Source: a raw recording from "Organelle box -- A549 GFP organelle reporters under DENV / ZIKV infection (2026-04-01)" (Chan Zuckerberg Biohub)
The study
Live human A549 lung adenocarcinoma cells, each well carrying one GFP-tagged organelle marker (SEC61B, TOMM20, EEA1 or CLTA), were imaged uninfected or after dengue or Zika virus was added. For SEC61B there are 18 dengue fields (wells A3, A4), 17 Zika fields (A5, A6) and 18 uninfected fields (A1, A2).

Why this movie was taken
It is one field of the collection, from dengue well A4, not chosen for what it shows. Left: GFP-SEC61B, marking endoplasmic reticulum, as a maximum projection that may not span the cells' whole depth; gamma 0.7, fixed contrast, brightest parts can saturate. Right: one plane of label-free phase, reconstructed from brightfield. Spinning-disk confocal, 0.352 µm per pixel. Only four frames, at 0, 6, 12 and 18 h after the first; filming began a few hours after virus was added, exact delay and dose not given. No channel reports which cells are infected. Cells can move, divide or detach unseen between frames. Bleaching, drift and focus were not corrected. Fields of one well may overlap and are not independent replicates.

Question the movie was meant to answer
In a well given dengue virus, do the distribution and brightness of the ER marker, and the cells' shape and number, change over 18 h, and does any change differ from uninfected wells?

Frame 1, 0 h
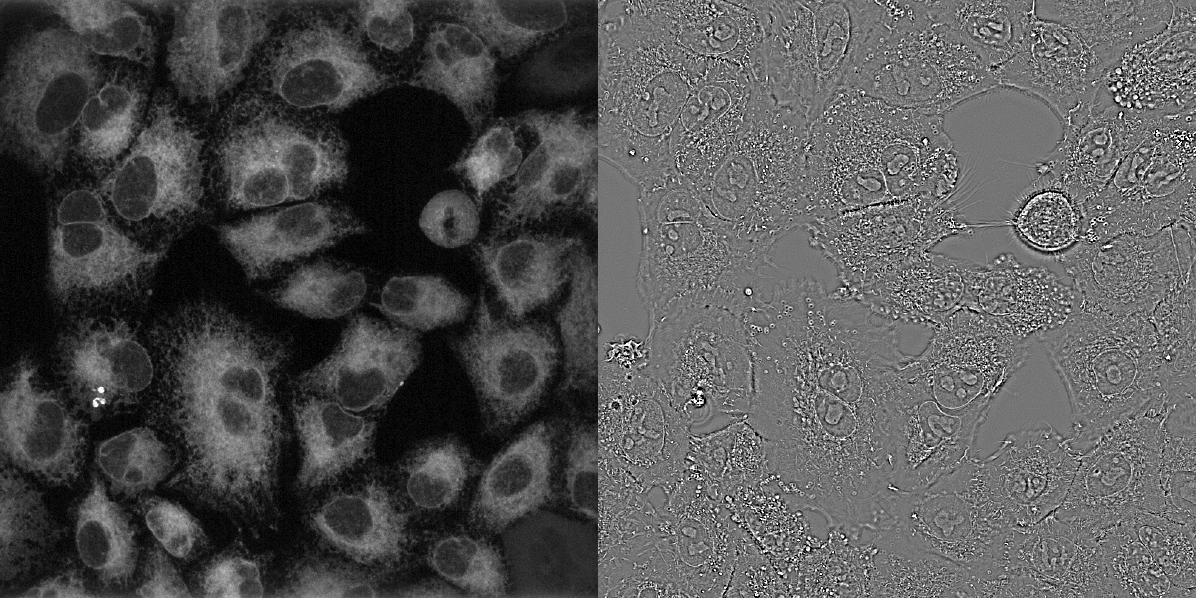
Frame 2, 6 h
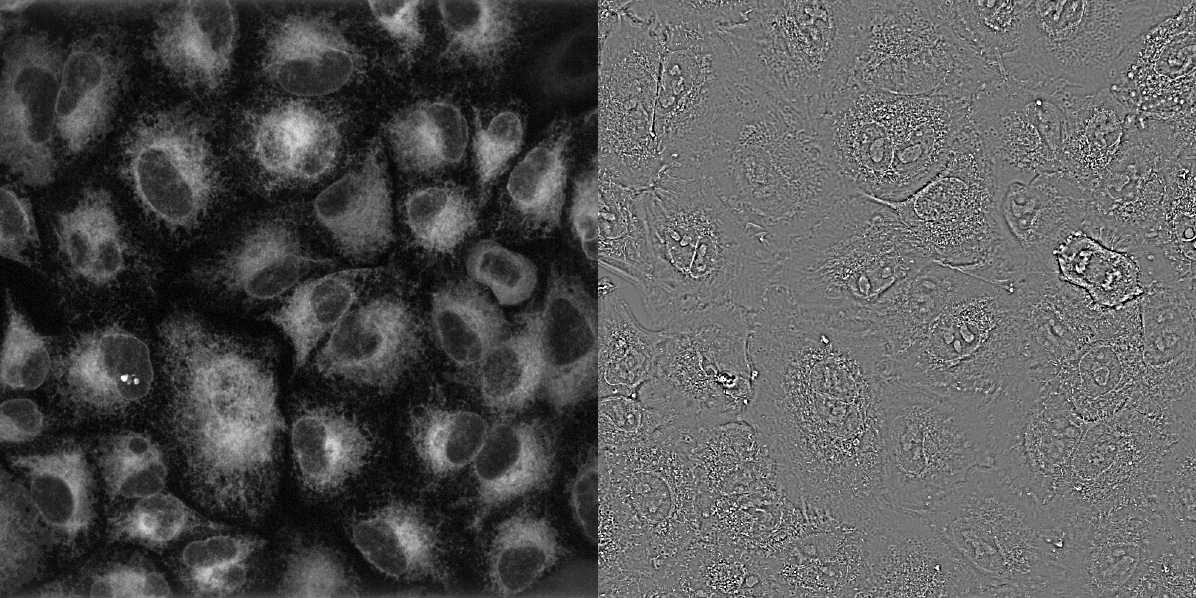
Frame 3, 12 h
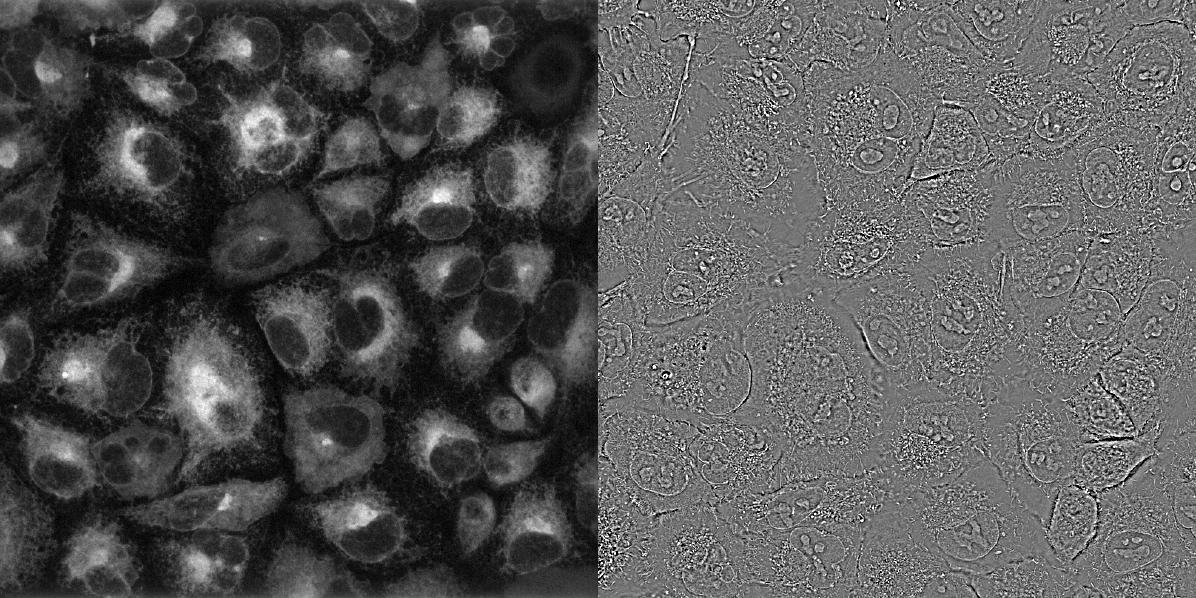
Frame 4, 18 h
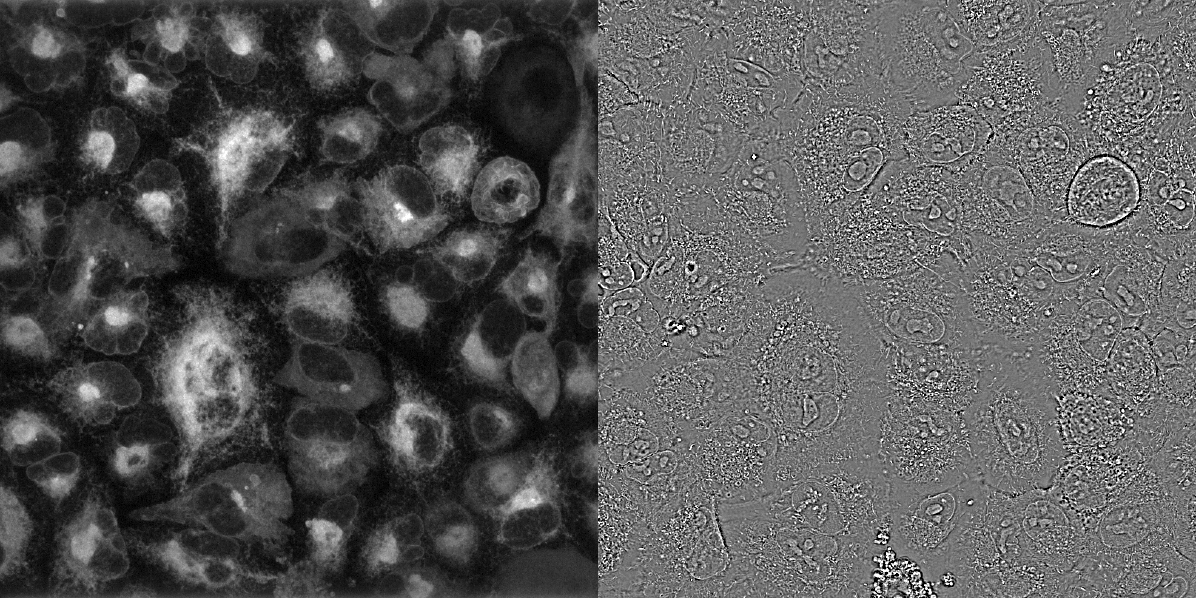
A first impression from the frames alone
A second cell state: dim, smooth SEC61B haze with no lace and a small bright juxtanuclear spot. These cells look unlike both lacy cells and mass-bearing cells. The central one stays hazy across 6 h, so the state is not a brief transition. A smoother triangular cell already present at 6 h may be an early form, but it cannot be traced. The nucleus stays darker than the cytoplasm, which argues against freely diffusing cleaved GFP, since that should enter the nucleus. ER converted to sheets or fine vesicles, or tail-anchored SEC61B released or misinserted into other membranes, fits better. Such cells were numerous in a field of the other dengue well and only isolated in two uninfected fields. This could be an alternative outcome of infection rather than a stage of mass formation.

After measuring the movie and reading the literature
Some cells in dengue wells spread ER marker
In one dengue-treated field, two traced cells went from a lacy, centrally bright pattern of an endoplasmic reticulum marker to an even haze with a small bright remnant within 6 hours, and similar hazy cells were seen in all three dengue fields opened.

Not testable here: infection of any single cell, membrane-bound versus cytosolic marker, and the rate of conversion. The traced cells were chosen because they changed.

The hazy cells are real. At 12 h the main movie has at least five flat cells with an even GFP-SEC61B veil, an interphase nucleus and usually a small bright body; at 18 h about seven. Three of the five stay hazy for 6 h. The 6 h triangular cell is not convincingly the same state.

Such cells occur in 3 of 3 dengue fields from two wells, strongly only in A3_5. The full combination was seen in 0 of 2 uninfected fields; look-alikes there are mitotic or abnormal. A spot search found none in eight uninfected frames and 5-13 per frame in dengue fields at 12 and 18 h, but it counts spots in any cell; only about 2 of 8 hits at 18 h in main lie in hazy cells.

Several measurements go against a sharply separate class. Evenness, texture, edge width and nuclear ratio all overlap with smooth cells in uninfected A2. The automatic smooth area is no higher in main (0.013-0.018) than in controls (up to 0.030) and stands out only in A3_5 at 18 h (0.048).

The main new fact is the order. In A3_5, two binucleate cells with bright centres and lace at 12 h were hazy at 18 h: p75/p25 fell from 3.47 to 1.77 and 2.60 to 1.58, and fine texture roughly halved. A multi-lobed cell changed earlier. Of four outlined uninfected cells, three became less even and one stayed smooth. So haze can follow gathering in these cells, against the reader's idea of a purely alternative outcome; other cells may take another route. Total signal changed by -4% and +22%, the latter with a larger outline, so conservation is only suggested.

Nuclei stay darker than cytoplasm (0.24-0.65), which argues against small free GFP. Yet one nucleus brightened as haze appeared, and the later fall matches unconverted neighbours, so that trend proves little. ER sheets, matrix or fine vesicles are plausible but untested; misplacement of the marker stays open. Maximum projection and compression can hide a fine network, so absence of lace is an absence at this resolution. Lacy neighbours in the same frames argue against a purely optical cause.

No paper accompanies the record. The nearest work, live Zika imaging, shows ER gathering into perinuclear compartments; Sec61beta-GFP crescents and rising perinuclear ER signal agree. A later even haze was not in the passages I read.

Imaging every 10-20 min with a luminal marker, a Golgi marker and viral protein staining would decide.

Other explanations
1) Separate fate, not a stage after mass formation. For: some cells have only a tiny spot; no main-movie hazy cell can be traced back. Against: 2 of 3 traced cells were centrally bright and lacy before haze. About 20% for most cells; both routes may exist.
2) Small soluble cleaved GFP. For: even filling; B's nuclear level rose 82->100 when its haze appeared. Against: dark nuclei, N/C 0.24-0.65; nuclear level lower at f4, though neighbours are equally low. About 10%.
3) Marker on plasma membrane, Golgi or other membranes. For: sharp edges, juxtanuclear spot or crescent. Against: plasma-membrane label in a maximum projection should also cover the nucleus; the spot may be a shrunken mass. About 20%.
4) Ordinary flat or low-expressing cells. For: uninfected A2 has smooth, sharp-edged cells with the same evenness, texture and N/C, and a larger smooth area than main. Against: traced conversions and the spot. Probably explains some cells.
5) Mitosis. For: two spot-bearing smooth cells in uninfected A2 look mitotic or abnormal (f3 190,150; f4 350,340). Against: dengue hazy cells show interphase nuclei and 3 persist 6 h.
6) Projection, focus, compression, display. A maximum projection can merge a thick dense network into an even veil, may omit depth, and movie compression removes fine detail; so 'no lace' cannot be read as 'no network'. Against this being the whole cause: lacy neighbours in the same frames, the same processing in all fields, and the change within traced cells; saturation at most 0.26% of pixels. A change in cell thickness is not excluded.

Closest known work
Nearest: PMC10754076 (passages opened): live SIM of ZIKV-infected HeLa; ER clusters merge into perinuclear main replication compartments; DENV also perinuclear. Same: the gathering stage. Left as new: a later even haze after gathering; not described in the passages read, followed to about 28 h.
PMC7708840 (passages opened): Sec61beta-GFP in ZIKV-infected U87, fixed at 48 h; dense perinuclear crescent. Same marker; no hazy stage in the passages read.
PMC9640912 (passages opened): live ER reporter in DENV-infected U2OS; perinuclear signal rises over 20 h; no even haze in the passages read.
PMC3366941 (passages opened): early DENV-2 ER rearrangement with concentration of GRP78/94; early, fixed.
PMC7161947 (passages opened): review of ER-shaping proteins and NS2B3 action on FAM134B; a possible cause, no such state described in the passages read.
PMC5021524 (abstract only): atlastin/reticulon imbalance fragments the ER; mitotic sheets; no virus.

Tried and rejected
Local texture over whole frames: dominated by noise and brightness. ROI texture, edge width and spot max/median: none separates hazy cells alone. Tracing the 6 h triangular cell: not possible. Signal conservation as evidence: weak, hand-drawn outlines; A's gain comes with a 73% larger outline and may include a neighbour. Not done: blinded cell counts, unbiased tracing of all cells, D's nuclear level at f3. A folder (other5) I had not opened was visible; a loop printed its percentiles; not used. Literature searches 28-30 gave no match to the hazy state.

